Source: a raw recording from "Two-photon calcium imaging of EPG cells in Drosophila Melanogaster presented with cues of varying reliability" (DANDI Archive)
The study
The authors image EPG neurons, the head-direction (compass) cells of the Drosophila central complex, in head-fixed flies walking on an air-supported ball, and ask how the reliability of cues shapes the head-direction signal and how cues are combined and learned.

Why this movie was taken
It belongs to the set in which a closed-loop visual stripe (it moves with the fly's own turns) changes contrast every 200 s. Adult female, fly 1, 60D05/GCaMP7f; GCaMP7f brightens with calcium, a proxy for activity. The view is the protocerebral bridge, running across the frame; each half maps the full circle of directions. Top: two-photon fluorescence, mean of 12 planes. Bottom: same view, rise above each pixel's 20th percentile in the clip, smoothed more; leftover brain movement also shows there. Dim stripe until 19.8 s, then bright stripe to the end at 59.46 s. 183 frames, about 0.33 s apart, each averaging 3 volumes, so depth and fast changes are lost. In-plane motion corrected; bleaching not. Contrast fixed; scale not recorded; rotated, possibly mirrored. Heading, logged every 1.5 s, ranged from -64 to 106 degrees relative to the start; the stripe and the fly are not shown.

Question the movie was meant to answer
Where in the bridge is EPG activity, how do its position, width and brightness vary over time, and do they differ between dim and bright stripe?

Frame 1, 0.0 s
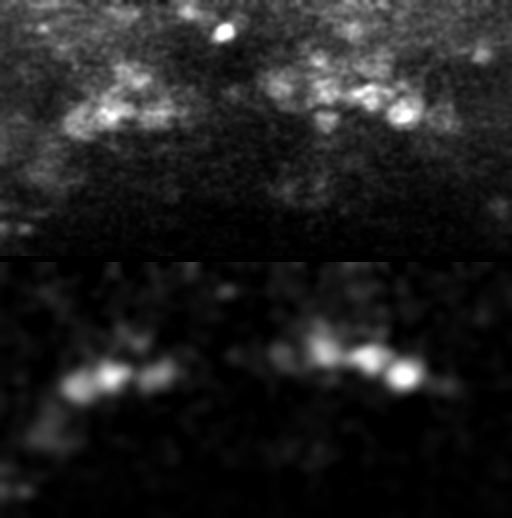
The compass network is holding one heading estimate, written twice: EPG neurons are active in a patch of about three neighbouring glomeruli in each half of the protocerebral bridge, while glomeruli near the midline and at the lateral ends stay dim. From other work, each EPG neuron has dendrites in one wedge of the ellipsoid body and sends its axon to one bridge glomerulus, so a single activity bump in the ring appears as two matched bumps here. Local excitation and broad inhibition, partly through Delta7 neurons in the bridge, keep the bump compact; PEN neurons shift it when the fly turns, and inhibitory visual ring neurons anchor it to landmarks.

GCaMP7f reports calcium in these terminals. The right-hand bump is strongest in its outermost bright glomerulus and the left-hand one in its middle one, with weaker flanks, as expected for a graded population code. A compact spot near the midline is bright in raw fluorescence but barely rises above its own baseline, so it is probably not part of the bump.

The stripe is dim now, so self-motion probably carries much of the estimate. The contrast step at 19.8 s tests whether a more reliable cue sharpens, strengthens or steadies the bump.

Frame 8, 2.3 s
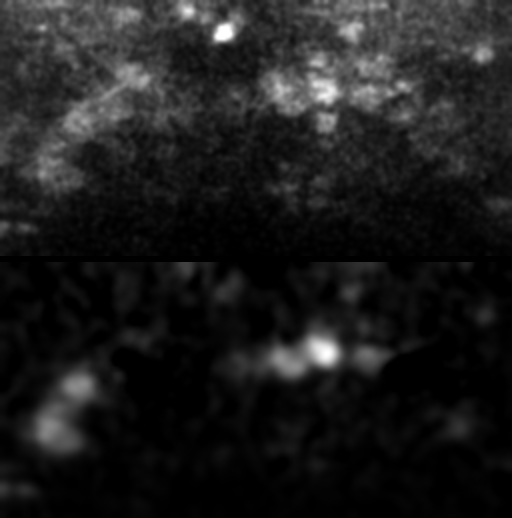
The compass network is updating its heading estimate, most simply because the fly is turning. After a small opposite nudge at 0.3 s, both bumps move the same way along the bridge: in the right half activity passes toward the midline, and in the left half toward the lateral end. The right-hand outermost active glomerulus goes dark by about 1.3 s, the shift pauses near 1.6 s, then the peak settles about two glomeruli from where it began. At roughly 45 degrees per glomerulus, that is a large turn, though calcium decay blurs its timing. Glomeruli exchange brightness in place while the midline spot stays put, so brain movement is not the cause.

Matched movement is expected if one ring bump is being rotated, probably by unequal drive to left and right PEN neurons. A faint glomerulus near the right lateral end may be the bump's wrap-around. The left bump is also weaker now, perhaps from uneven labelling or sampling between glomeruli.

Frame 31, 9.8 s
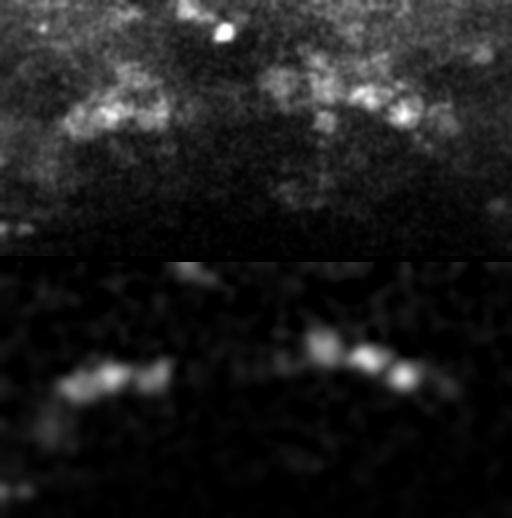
The compass network carries its heading estimate further the same way, then brings it back close to where it began. From 3.6 to 5.9 s, EPG activity spreads to the glomeruli around the midline while both lateral ends of the bridge light up. This supports the earlier wrap-around guess: the ring bump has reached the point where each half of the bridge is cut open, so one bump appears in several pieces. The fly did turn: logged heading changes by 83 degrees between 3.0 and 6.0 s and swings back 50 degrees by 7.5 s, and the bump moves by similar amounts. At 4.5 s, though, the bump has already reached the cut while the log has changed by only 18 degrees.

By 7.2 s the far lateral signal on the right is fading. The bump is back in the right half's inner glomeruli by 7.8 s, stays near there until 9.5 s, then moves about one and a half glomeruli by 9.8 s, outward on the right and inward on the left, as a counter-turn that flips the PEN imbalance would produce.

The bump dims and flattens at 3.3 s, just as the wrap-around pieces appear, and is brighter again on the return. In other work EPG bump amplitude varies with turning speed (PMC5440168), so slower movement is possible, as is a fast sweep blurred by calcium. With the stripe still dim throughout, contrast cannot explain these swings.

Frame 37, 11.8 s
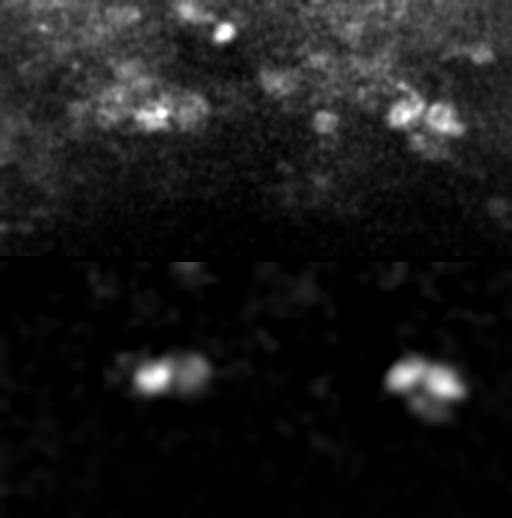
The compass network finishes a fast shift, holds its heading estimate, then starts to move on in the same direction. Between 9.8 and 10.1 s the right bump's peak moves outward and the left one's inward, by about one glomerulus, and activity drops from three or four glomeruli per side to about two bright ones with weak flanks. A turn drives this shift: logged heading changes by 129 degrees between 9.0 and 10.5 s, and over the same time the bump moves about three glomeruli, roughly 140 degrees. The broad bump at 9.8 s was probably partly smear, since slow calcium decay and frame averaging leave a trail behind a moving bump. Recurrent excitation and broad inhibition would then hold the compact pattern, which barely changes until 11.4 s, probably while the fly walks straight or pauses.

By 11.8 s the outer right glomerulus matches its neighbour and a fainter one beyond lights up, while on the left the medial flank brightens and the lateral flank fades, suggesting another small turn. The bump is thus already compact and stable under the dim stripe, so width comparisons across contrast must account for turning speed.

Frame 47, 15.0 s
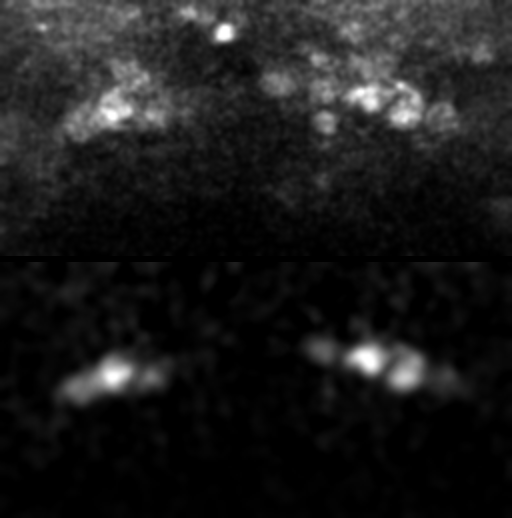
The compass network moves its heading estimate slightly farther out and back, then swings it in the direction of the first turn, with one brief reversal. At 12.1 s activity leaves the right bump's inner partner for the two glomeruli farther out, and it returns by 12.4 s. By 13.4 s the right bump's peak has moved one glomerulus toward the midline as its outer partners fade, while left-hand activity spreads laterally; by 14.0 s both have gone further. At 14.4 s both halves step back: the outer right glomerulus brightens again and the left peak returns medially. Decay of old calcium can only dim a glomerulus, so this rebrightening means EPG neurons there were driven again. By 15.0 s the bump has moved past its 14.0 s position.

The whole swing matches a turn: logged heading changes by 87 degrees between 12.0 and 15.0 s, and the bump by about 80 degrees. The matched step back at 14.4 s is too brief for the heading log, so it is probably a quick counter-turn relayed by PEN neurons, but jitter of the estimate under the dim stripe is possible. The wider bump at 15.0 s, about four right glomeruli including faint flanks, follows this rapid shift, so smear again explains it better than lost certainty.

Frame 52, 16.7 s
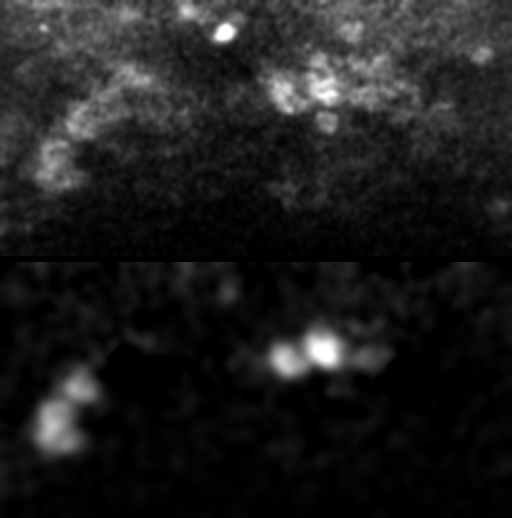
The compass network settles, then rotates its heading estimate again toward the point where each half of the bridge is cut open. From 15.0 to 15.7 s the right peak stays put while its outer partner fades, leaving two active glomeruli, which supports reading the earlier width as a calcium trail. The pattern nearly holds until 16.0 s.

By 16.3 s the right peak has moved one glomerulus toward the midline, and by 16.7 s the next medial one has joined it. On the left, EPG activity passes to the lateral end, a matched shift of one to two glomeruli that fits a resumed turn driven through PEN neurons. The trailing right glomerulus drops from bright to weak within about 0.3 s, so its EPG input has probably ended, perhaps helped by Delta7 inhibition.

Unlike at 3.6–5.9 s, the right lateral end stays dark, so the bump has not clearly wrapped. It stays compact and bright on the right, still under the dim stripe.

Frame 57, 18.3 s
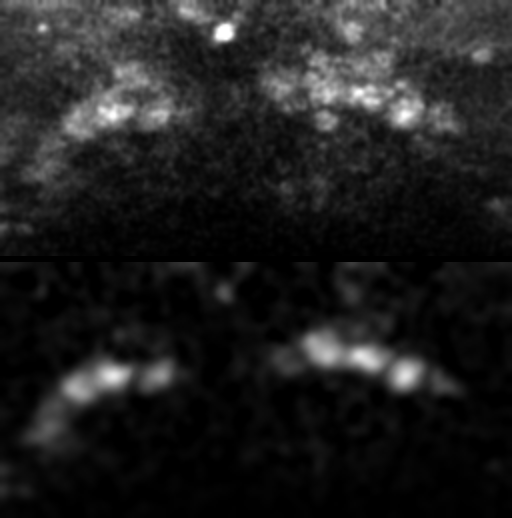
The compass network reverses its heading estimate, away from the point where each half of the bridge is cut open, in two steps with a partial return between them. By 17.3 s EPG activity has moved outward on the right, where the medial partner fades and two glomeruli farther out light up, and inward on the left. From 17.6 to 18.0 s both halves slip back: the medial right and lateral left glomeruli rebrighten, so their EPG neurons were driven again. Within one frame, by 18.3 s, the bump then jumps outward past its 17.3 s position, and a left glomerulus nearer the midline lights up.

The two halves stay matched, which fits alternating left and right PEN drive during quick turns, though drift of a weakly anchored estimate is still possible. Activity now spans about four right glomeruli plus a faint fifth. Newly driven neurons probably overlap with decaying calcium in those just left, so this width is not evidence of a less certain estimate before the contrast step.

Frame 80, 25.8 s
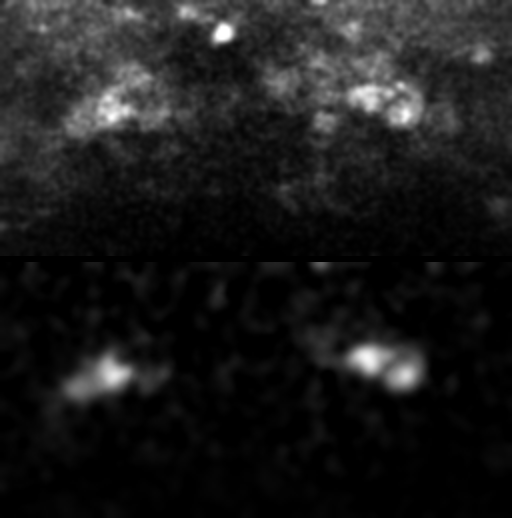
The compass network keeps swinging its heading estimate back and forth as the stripe turns bright at 19.8 s. The bump swings outward on the right and medially on the left by 18.6 s, then back toward the midline by 19.6 s, when it is broad. After the step it moves outward again by 20.3 s and holds until 21.2 s. It is back near the inner position from 22.2 to 22.9 s. Two quick swings follow, outward at 23.5 and 24.8 s with a return at 24.2 s, and by 25.8 s the bump lies between the two positions.

Similar swings occurred under the dim stripe. The move just after the step covers about 45 degrees while logged heading changes by 25, so a turn relayed by PEN neurons explains part of it, and a visual correction through ring neurons could add the rest. One move cannot decide this, because bump and heading disagree by that much at other times too.

EPG activity narrows to nearly one right glomerulus while the bump holds at 20.3–21.2 s, broadens to three during the fast moves at 23.8 and 24.5 s, and contracts to two by 25.8 s. Peaks are not clearly brighter than before. Thus the bright cue has not yet clearly sharpened, strengthened or steadied the bump.

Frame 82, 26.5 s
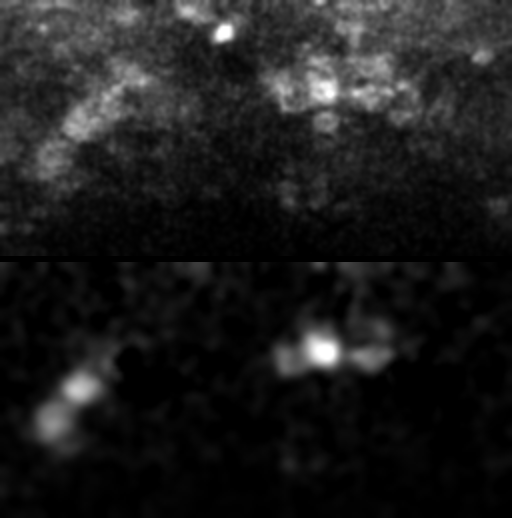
The compass network rotates its heading estimate again, toward the point where each half of the bridge is cut open. At 26.1 s the right half's middle glomerulus is still brightest while its medial neighbour lights up and its outer partner dims. By 26.5 s that medial neighbour is the peak, with weak flanks on both sides. On the left, EPG activity passes laterally by the same step.

The estimate thus moves by roughly one to one and a half glomeruli, perhaps 45–70 degrees, in about 0.7 s. This stepwise handover favours a fast sweep, as unequal PEN drive during a turn would produce, over an abrupt jump to a new cue position, though frame averaging makes that tentative. The flank behind the right peak may be decaying calcium, but the newly lit flank ahead must be freshly driven. The right lateral end stays dark, so there is no clear wrap-around.

The bright stripe has not held the bump still, nor should it if the fly is turning in closed loop.

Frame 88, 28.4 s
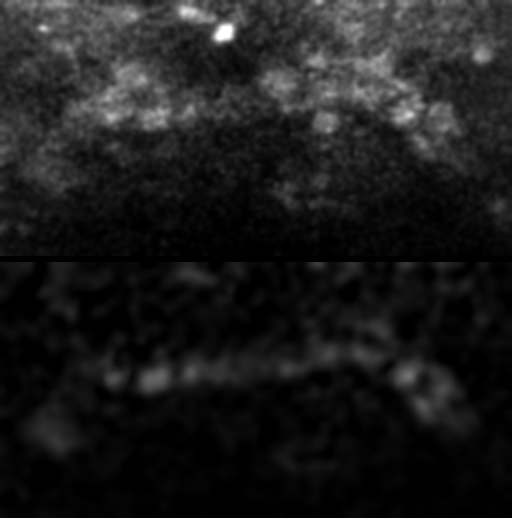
The compass network swings its heading estimate back away from its 26.5 s position, and then its bump flattens. EPG activity holds until 26.8 s, shifts outward on the right and medially on the left by 27.1 s, slips partly back at 27.4 s as the medial right glomerulus rebrightens, then moves outward again through 28.1 s. The two halves stay matched, which fits alternating PEN drive during turns.

By 28.4 s the peaks have collapsed within about one frame. Weak activity now spreads along both halves: the outer right glomeruli, the near-midline left ones, a faint band across the midline and a dim left lateral end. Every glomerulus carries some signal and none stands out, so the network has no clear single heading at this moment. The bump sat in the middle of each half just before, well away from the point where each half is cut open, so weak labelling near the cut cannot explain the collapse.

Logged heading changes by only 19 degrees between 27.0 and 28.5 s, though a fast turn out and back between readings could smear activity round the ring. A brief weakening of the recurrent excitation or inhibition that shapes the bump is the other guess. The midline spot stays bright and the tissue does not shift, arguing against a general loss of signal. A bright stripe evidently does not guarantee a strong bump.

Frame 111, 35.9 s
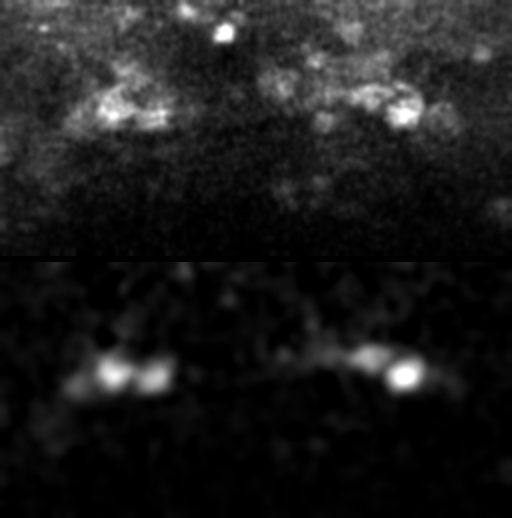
The compass network rebuilds a strong, compact bump after the 28.4 s collapse, then sweeps its heading estimate through a wide arc. At 28.7 s weak EPG activity is still spread along the whole bridge. By 29.1 s, one frame later, it is gathered in about two outer right glomeruli and one main left glomerulus, within about one glomerulus of where it sat before the collapse. Logged heading changes by only 16 degrees between 28.5 and 30.0 s, so the network recovered nearly the right heading. Recurrent excitation probably restored the peak, with the bright stripe or surviving weak activity setting its place.

After a near hold from 30.4 to 31.0 s, the bump has moved one glomerulus outward on the right and medially on the left by 32.0 s. It then reverses, with a pause and small step back at 33.7–34.0 s, and has shifted about three glomeruli by 34.6 s, when it nears the left lateral end and occupies the right half's inner glomeruli. By 35.9 s it has returned by one to two, with a faint trail toward the midline that probably reflects decaying calcium.

Logged heading makes the same excursions, 53 degrees one way by 31.5 s, 83 back by 34.5 s and 46 out again by 36.0 s. The halves stay matched, fitting turns relayed by PEN neurons. Under the bright stripe the bump is compact and mobile because it follows the fly.

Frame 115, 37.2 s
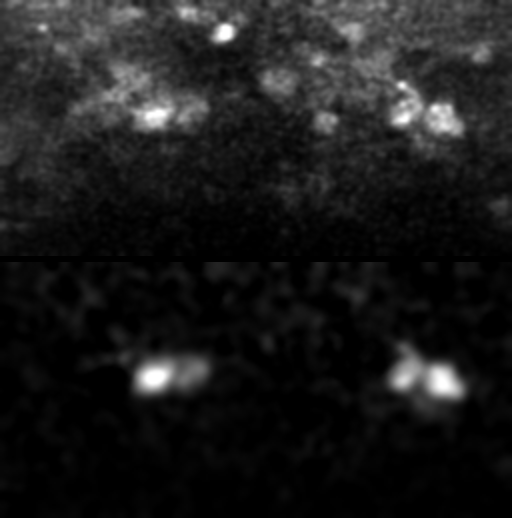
The compass network carries its heading estimate on in the direction of its return from the left lateral end, with one brief step back. By 36.3 s the outer right glomerulus lights up while the medial one fades, and the left peak moves medially. At 36.6 s both halves slip back, with the medial right glomerulus rebrightening, so its EPG neurons were driven again. The outward shift resumes at 36.9 s, and by 37.2 s the bump has moved about one glomerulus in total, perhaps 45 degrees.

The faint trail near the midline largely vanishes by 36.3 s, supporting residual calcium. The matched halves again fit alternating PEN drive during quick turns. Similar step-backs occurred under the dim stripe, so their recurrence here weakens, without excluding, the idea that they reflect poor visual anchoring.

The bump ends with about two active glomeruli per side and little trail, compact despite the movement. Earlier dim-stripe bumps could be this narrow too, so brightness need not be the cause.

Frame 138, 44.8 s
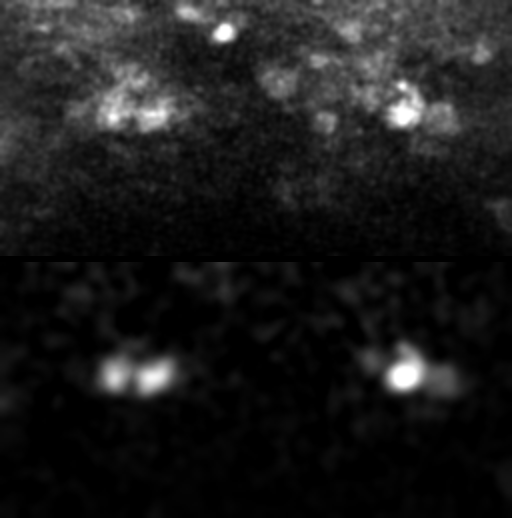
The compass network swings its heading estimate out, back, out and back again, in sweeps of about one to two glomeruli. By 38.6 s EPG activity leaves the right bump's medial glomerulus. By 39.9 s it is shared equally with the next one outward, where the bridge curves, as the left bump shifts medially. By 41.2 s both halves have reversed by nearly two glomeruli, perhaps 80 degrees. A smaller outward excursion at 43.1–43.5 s ends at 44.8 s in almost exactly the 42.1 s pattern.

These matched reversals follow the fly's turns: logged heading reaches its outward extremes of -54 degrees at 39.0 s and -35 at 43.5 s, and is near -6 at 42.0 s. The repeated return therefore mostly means the fly came back to a similar heading and the compass returned with it. With the bright stripe in closed loop, self-motion and vision agree, so which of them fixes the estimate cannot be separated. The equal pair at 39.9 s probably encodes a direction between two glomeruli.

The left bump is dimmer at 39.9 s while the right stays bright, which favours uneven labelling or sampling over loss of network activity. Single-side brightness is therefore a poor guide to contrast effects.

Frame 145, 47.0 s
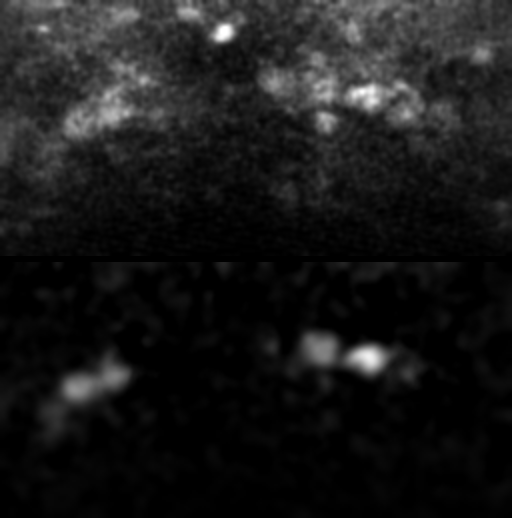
The compass network rotates its heading estimate toward the point where each half of the bridge is cut open, snaps back, then makes the same move again and goes further. EPG activity holds until 45.1 s. By 45.7 s the right peak has passed one glomerulus toward the midline and the left bump has spread laterally. By 46.4 s both halves are back in nearly the 44.8 s pattern, the old right peak fully rebrightened by fresh drive. The second sweep passes through almost the same shared pattern at 46.7 s as the first did at 45.4 s, and by 47.0 s a further medial glomerulus is clearly active.

This stepwise, matched path fits two turns relayed by PEN neurons, with a quick counter-turn between. At 47.0 s the flank ahead outshines the one behind, so the width is not just a calcium trail.

The right peak is brightest whenever it occupies the 44.8 s glomerulus and weaker when shared, so brightness depends partly on bump position, which could mimic a contrast effect.

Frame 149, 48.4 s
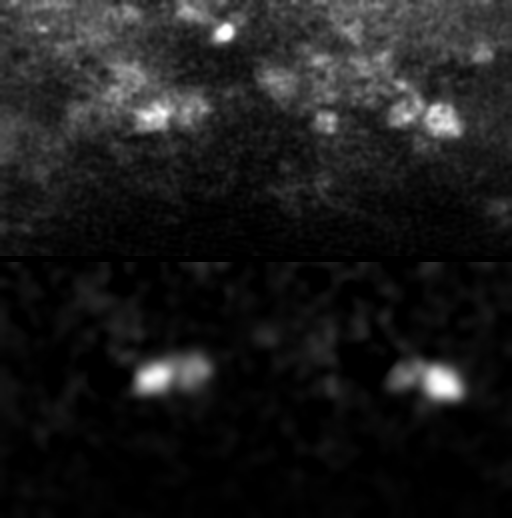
The compass network finishes its move toward the cut, then throws its heading estimate back the other way in the fastest shift of this stretch. At 47.4 s the medial right glomerulus becomes the peak and the left bump moves laterally, close to the lateral end, confirming that the flank leading at 47.0 s was newly driven. By 47.7 s the old right partner has rebrightened, starting the return. Within the next frame both halves then move about two glomeruli, outward on the right and medially on the left. By 48.4 s the right peak is three glomeruli from its 47.4 s position and the bump as a whole has moved about 115 degrees.

A rapid turn with strongly unequal PEN drive fits. Logged heading changes by only 36 degrees between 46.5 and 48.0 s, but those readings fall on either side of the excursion and miss its extreme. The bump ends up agreeing with the logged heading, though frame averaging could still hide a jump to a visually corrected position. The weak tail at 48.0 s is probably decaying calcium, since it is nearly gone by 48.4 s. The bump ends compact and bright on both sides, so this large shift did not disrupt it, unlike the 28.4 s collapse.

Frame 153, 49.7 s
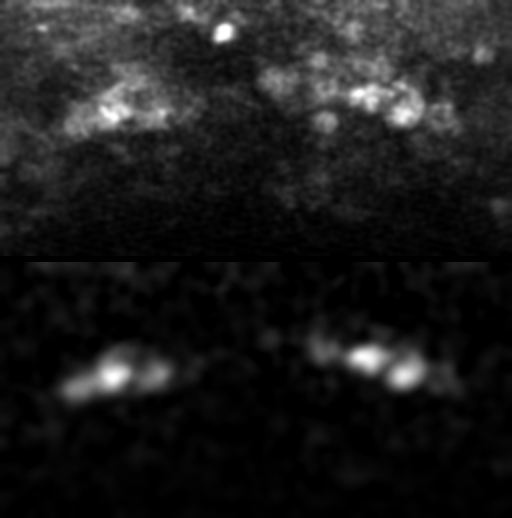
The compass network rotates its heading estimate back toward the cut, this time smoothly and with no step back. In the right half, EPG activity is handed medially in order: the outer glomerulus and its medial neighbour are about equal at 48.7 s, the neighbour dominates by 49.0 s, the next one in lights up at 49.3 s and is slightly the brighter by 49.7 s. The left half passes activity laterally in step. The move covers about one and a quarter glomeruli, perhaps 55 degrees, in 1.3 s.

Visiting each intermediate direction fits a sustained turn relayed by unequal PEN drive, better than a jump to a visually corrected heading.

The bump widens from about two right glomeruli at 49.0 s to four including faint flanks. The outer glomerulus behind only fades, over about a second, as a calcium trail should, while the faint medial one ahead is newly driven. Movement therefore explains this width under the bright stripe without any loss of certainty.

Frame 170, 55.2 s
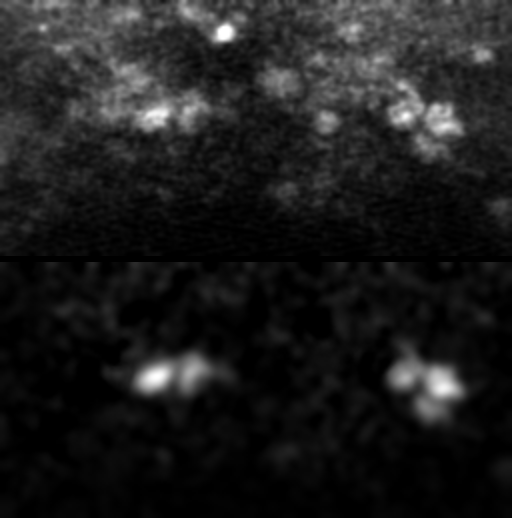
The compass network reverses its heading estimate, swings it back toward the cut with a weaker bump, then returns it in two stages and carries it farther out. By 50.6 s EPG activity has moved a little over half a glomerulus outward on the right and medially on the left. By 51.6 s it has crossed about one and a half the other way: the right glomerulus that dominated is dark, and the left lateral end lights up faintly. It starts back at 51.9–52.3 s, slips toward the cut again at 52.6 s, then jumps more than one glomerulus outward by 53.3 s. After a small step back at 54.2–54.6 s, the outer right glomeruli lead by 55.2 s.

The matched halves again fit alternating turns relayed by PEN neurons, and logged heading agrees, turning 24 degrees one way by 52.5 s, then 60 degrees back by 54.0 s. Both halves stay dim from 51.6 to 52.9 s. At 52.3 s the right half's middle active glomerulus is the peak yet is weaker than it was at 49.7 s, so uneven labelling cannot be the whole explanation. Smear from the repeated quick reversals, or slower walking, probably contributes.

The bump recovers by 53.3 s, so under the bright stripe its strength still fluctuates while its position keeps following the fly.

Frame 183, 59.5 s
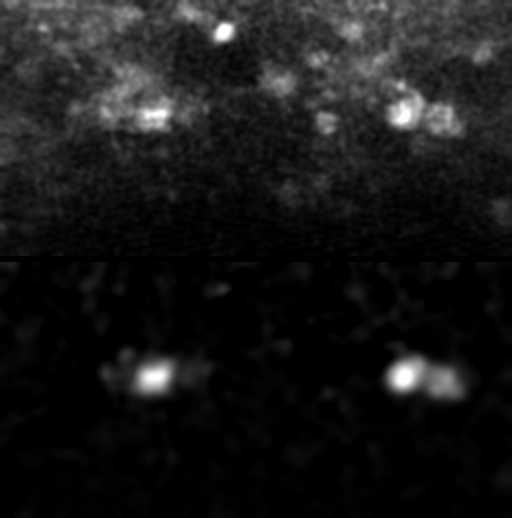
The compass network makes two more out-and-back swings of its heading estimate, then holds it as the recording ends. By 55.5 s EPG activity has left the right bump's medial glomerulus for the two farther out. By 56.5 s that medial glomerulus is the peak and the left bump has spread laterally, a matched move of over one glomerulus. The bump drifts out again through 57.5 s, and at 58.2 s nearly one right glomerulus carries it. The dark medial glomerulus is the peak again by 58.8 s, so its EPG neurons were freshly driven, and the pattern nearly holds to 59.5 s.

Logged heading swings the same way, from -64 degrees at 55.5 s to 7 at 57.0 s and -16 at 58.5 s. Across the recording the bump follows heading with a gain near one and a lag of about a quarter second, as expected if turns relayed by PEN neurons move it. Its offset from heading is steady from about 12 s onward, through the contrast step and to the end; the larger, different offset before about 10 s fell within the dim period. The bump is usually compact and moves often under both contrasts, and peak strength after 10 s differs by only a few percent between them. One short, unequal comparison, with bleaching uncorrected, cannot exclude a modest effect.

